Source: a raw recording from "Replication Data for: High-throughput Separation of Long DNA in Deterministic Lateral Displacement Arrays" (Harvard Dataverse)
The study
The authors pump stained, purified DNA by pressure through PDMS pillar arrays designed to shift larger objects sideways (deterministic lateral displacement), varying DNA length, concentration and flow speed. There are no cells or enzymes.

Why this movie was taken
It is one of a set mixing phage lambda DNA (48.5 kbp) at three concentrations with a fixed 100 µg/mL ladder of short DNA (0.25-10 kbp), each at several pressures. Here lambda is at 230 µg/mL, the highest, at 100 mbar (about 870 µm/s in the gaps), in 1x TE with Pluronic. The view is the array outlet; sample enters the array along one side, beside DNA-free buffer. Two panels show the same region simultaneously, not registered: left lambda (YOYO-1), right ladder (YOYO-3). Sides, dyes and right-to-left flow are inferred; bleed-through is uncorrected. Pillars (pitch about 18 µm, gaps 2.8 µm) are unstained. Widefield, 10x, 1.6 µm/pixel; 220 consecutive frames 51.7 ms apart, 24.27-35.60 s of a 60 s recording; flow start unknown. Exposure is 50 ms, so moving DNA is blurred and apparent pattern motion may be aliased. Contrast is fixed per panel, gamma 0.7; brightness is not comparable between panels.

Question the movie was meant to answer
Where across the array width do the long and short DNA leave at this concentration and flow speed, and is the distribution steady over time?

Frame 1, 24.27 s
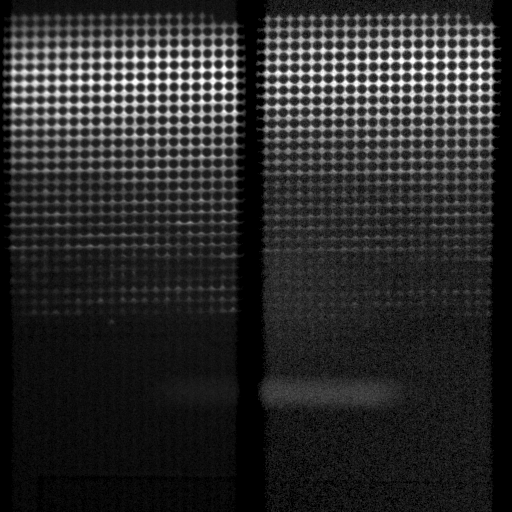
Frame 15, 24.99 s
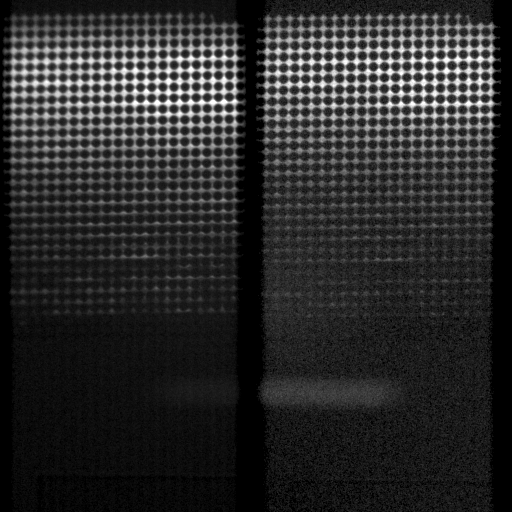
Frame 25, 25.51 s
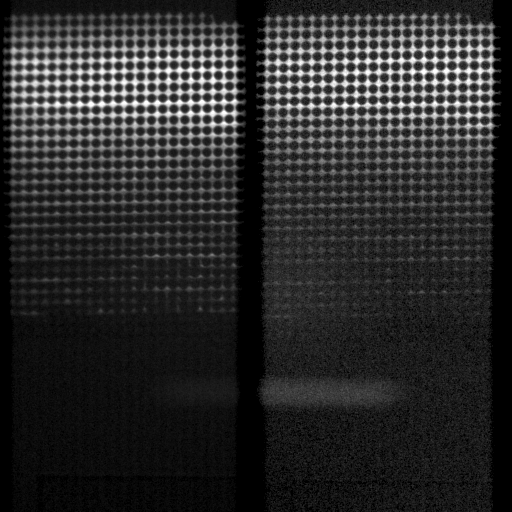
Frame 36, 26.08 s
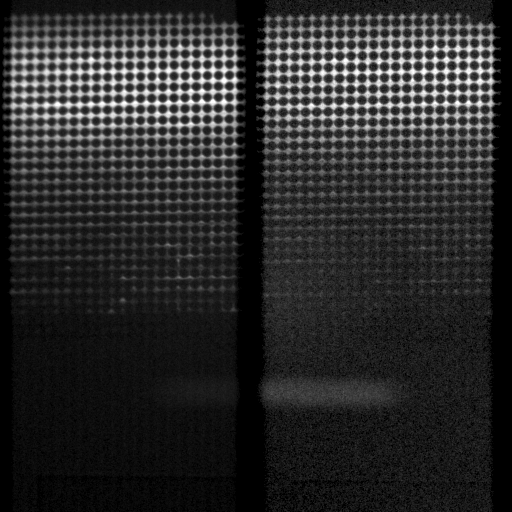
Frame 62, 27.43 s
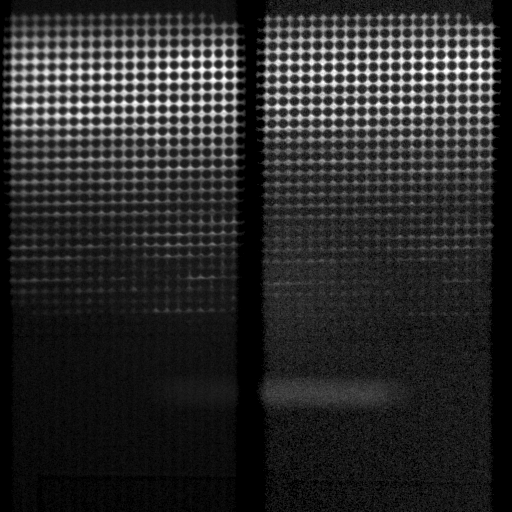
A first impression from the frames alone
Irregular lateral swings of the crowded lambda stream are carried through the outlet as intact parcels. Seen: the buffer-side edge and peak of the dense band shift outward by up to about three lanes. Each shift appears at the upstream end first (near 24.6, 28.8, 30.4, 32.7 and weakly 34.7 s), crosses at roughly 300-350 µm/s, and then the tail follows at the same speed. Driving pressure is nominally constant. Known: overlapping lambda forms elastic waves in other pillar arrays. Inference: the disturbance is made upstream and is frozen in by the time it reaches the outlet, so the outlet lane of a given chain depends on when it left. A time-averaged profile would then mistake slow wandering for true lateral dispersion. Elastic instability and irregular feed both remain possible.

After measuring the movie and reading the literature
Crowded DNA leaves in patchy, carried streaks
In one recording, and again in a second at higher pressure, crowded DNA leaves the pillar array as bright and dim patches carried along each lane, slower in the dense stream than beside it, rather than as a stream swinging bodily from side to side; what makes the patches is untested.

The cause of the unevenness is untested: no inlet movie, no beads, no dilute movie at the same pressure. What follows is what the outlet shows.

An array of this kind should deliver each DNA length to a fixed lane. Here, in 27 of 27 lanes, the brightness seen upstream reappears downstream after a delay, above each lane's own null (20 of 27 with r above 0.7). The patches ride along their lanes. At the dense edge they travel at about 311 um/s, as the first reader said. The 500 mbar movie repeats this in 27 of 27 lanes. Dilute lambda at 10 mbar is also carried (pooled bands, r 0.30-0.40), so carriage itself is ordinary.

Two parts of the first reading fail. The stream does not swing bodily: edge displacement explains 13-17% of fast variance and the peak stays in lanes 5-7. Only 2 of 5 listed events stand at their stated times. The largest change, a retreat from 32.5 to 34.5 s, is a loss from the shoulder (to 0.77-0.78) with no core gain (0.95-1.00) in 6 of 6 windows. And patches do not share a speed: 265 um/s in the core, 467 in the flank; 1370 and 2083 at 500 mbar, with lane-speed rank correlations of 0.97 and 0.94. Dilute lambda shows no ordered gradient, though weakly and not in the core's lanes. A thicker stream flowing slower is my inference.

Is crowding the cause? The dilute ladder is much steadier (0.006-0.007 at 10 mbar, 0.031-0.045 at 2000 mbar, against about 0.10). Against this, dilute lambda fluctuates by 0.05-0.11. Counting a few hundred molecules might explain about 5% of that, on an assumed depth. I put crowding at 50% and uneven feed at 35%, partly overlapping with viscosity contrast. I also withdraw my match to an estimated liquid speed of 307 um/s: dilute lambda and the flank both move at 0.42-0.58 of listed gap speed, the core at 0.30-0.37.

The ladder panel copies lambda (20 of 20 lanes, r 0.91-0.98) and is not independent. Depth summation in widefield might contribute to the gradient; exposure blur cannot create the delays; the excerpt is too short for interval statistics.

The nearest paper is the source, which reports unstable crowded T4 streams above about 1 mm/s; related DNA waves are published. Left as new is the lane-resolved carriage with a slower core, in two movies of one concentration. That is modest.

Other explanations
1. Uneven feed or incompletely mixed sample (about 35%). Would give the same carried streaks. Not excluded. The 32.5-34.5 s loss of shoulder DNA without core gain, 6 of 6 windows, fits changing supply as well as an instability. Whole-edge steering by pressure is disfavoured for fast changes (shift 13-17%).

2. Viscosity contrast of thick stream beside buffer, without elasticity (about 15%). Supported by the speed gradient; outlet movies cannot separate it from elasticity.

3. Wave generated or moving through the view (about 3%). Disfavoured by constant-speed downstream streaks; slower core speed is not by itself proof against it, since true liquid speed was not measured.

4. Setup unsteadiness: the 2000 mbar dilute ladder wobbles at its steep edge (0.045-0.12, r 0.96-0.97, shift 0.06-0.07 lane). Real but small; cannot give streaks delayed by 12-18 frames.

5. Lamp, focus, stage (under 2% for streaks): would be simultaneous along x. Up to about 3% of the slow fall may be optical (rod, r 0.73 with the stream).

6. Geometry, such as a side wall or lane-dependent pillar spacing, making the speed gradient: the dilute 10 mbar lambda shows no ordered gradient (54, 76, 67, 57 um/s), but over lanes 15-27 only, while the core lies in lanes 3-8, and with weak r. Not excluded.

7. Bleed-through for the ladder panel: open.

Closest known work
Nearest: PMC9611613 (opened, source): same device type; unstable position and concentration along crowded T4 streams, including a pulsing inlet. Left as new: timed lane-by-lane carriage and slower core, for lambda, at 870 um/s.

PMC10893274 (opened, parts): DNA waves and fluctuations in quadratic, hexagonal, disordered arrays, growing with flow speed and starting after about 50 rows. Differs: no stream beside buffer in a displacement array.

PMC10603618 (opened, passages): waves in triangular-pillar arrays; onset depends on Deborah number; notes locally higher viscosity in waves. Differs in geometry.

PMC5517621 (opened, passages): viscous core in water sheath, interfacial waves. Differs: glycerol, open channel, higher Reynolds number. A slower viscous stream beside a thin one is ordinary fluid mechanics.

PMC5827740 (abstract only): viscoelastic fluids change sorting size.

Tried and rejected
Rigid swing for fast changes: rejected. Slow inward shift conserving DNA: rejected, 6 of 6 windows show no core gain. Single speed: rejected. Filter choice as source of the gradient: rejected (10-80 frames). My own 307 um/s liquid-speed match: withdrawn after the dilute control. Wandering mistaken for dispersion: not supported; edge SD about half a lane against a shoulder about 6 lanes wide.

Projection, averaging, excerpting: widefield sums over depth, so lane speed is brightness-weighted and a depth-dependent DNA distribution could contribute to the gradient; not tested. A 50 ms exposure blurs parcels but cannot delay them along x. The 11.3 s excerpt holds a single slow retreat, so no interval statistics are possible. Gamma was undone before measuring; 0.04-0.13% of pixels saturate; no repeated frames. At 500 mbar the crossing takes only about 3-5 frames. The 50-60% edge at 500 mbar jumps between lanes and was not used.

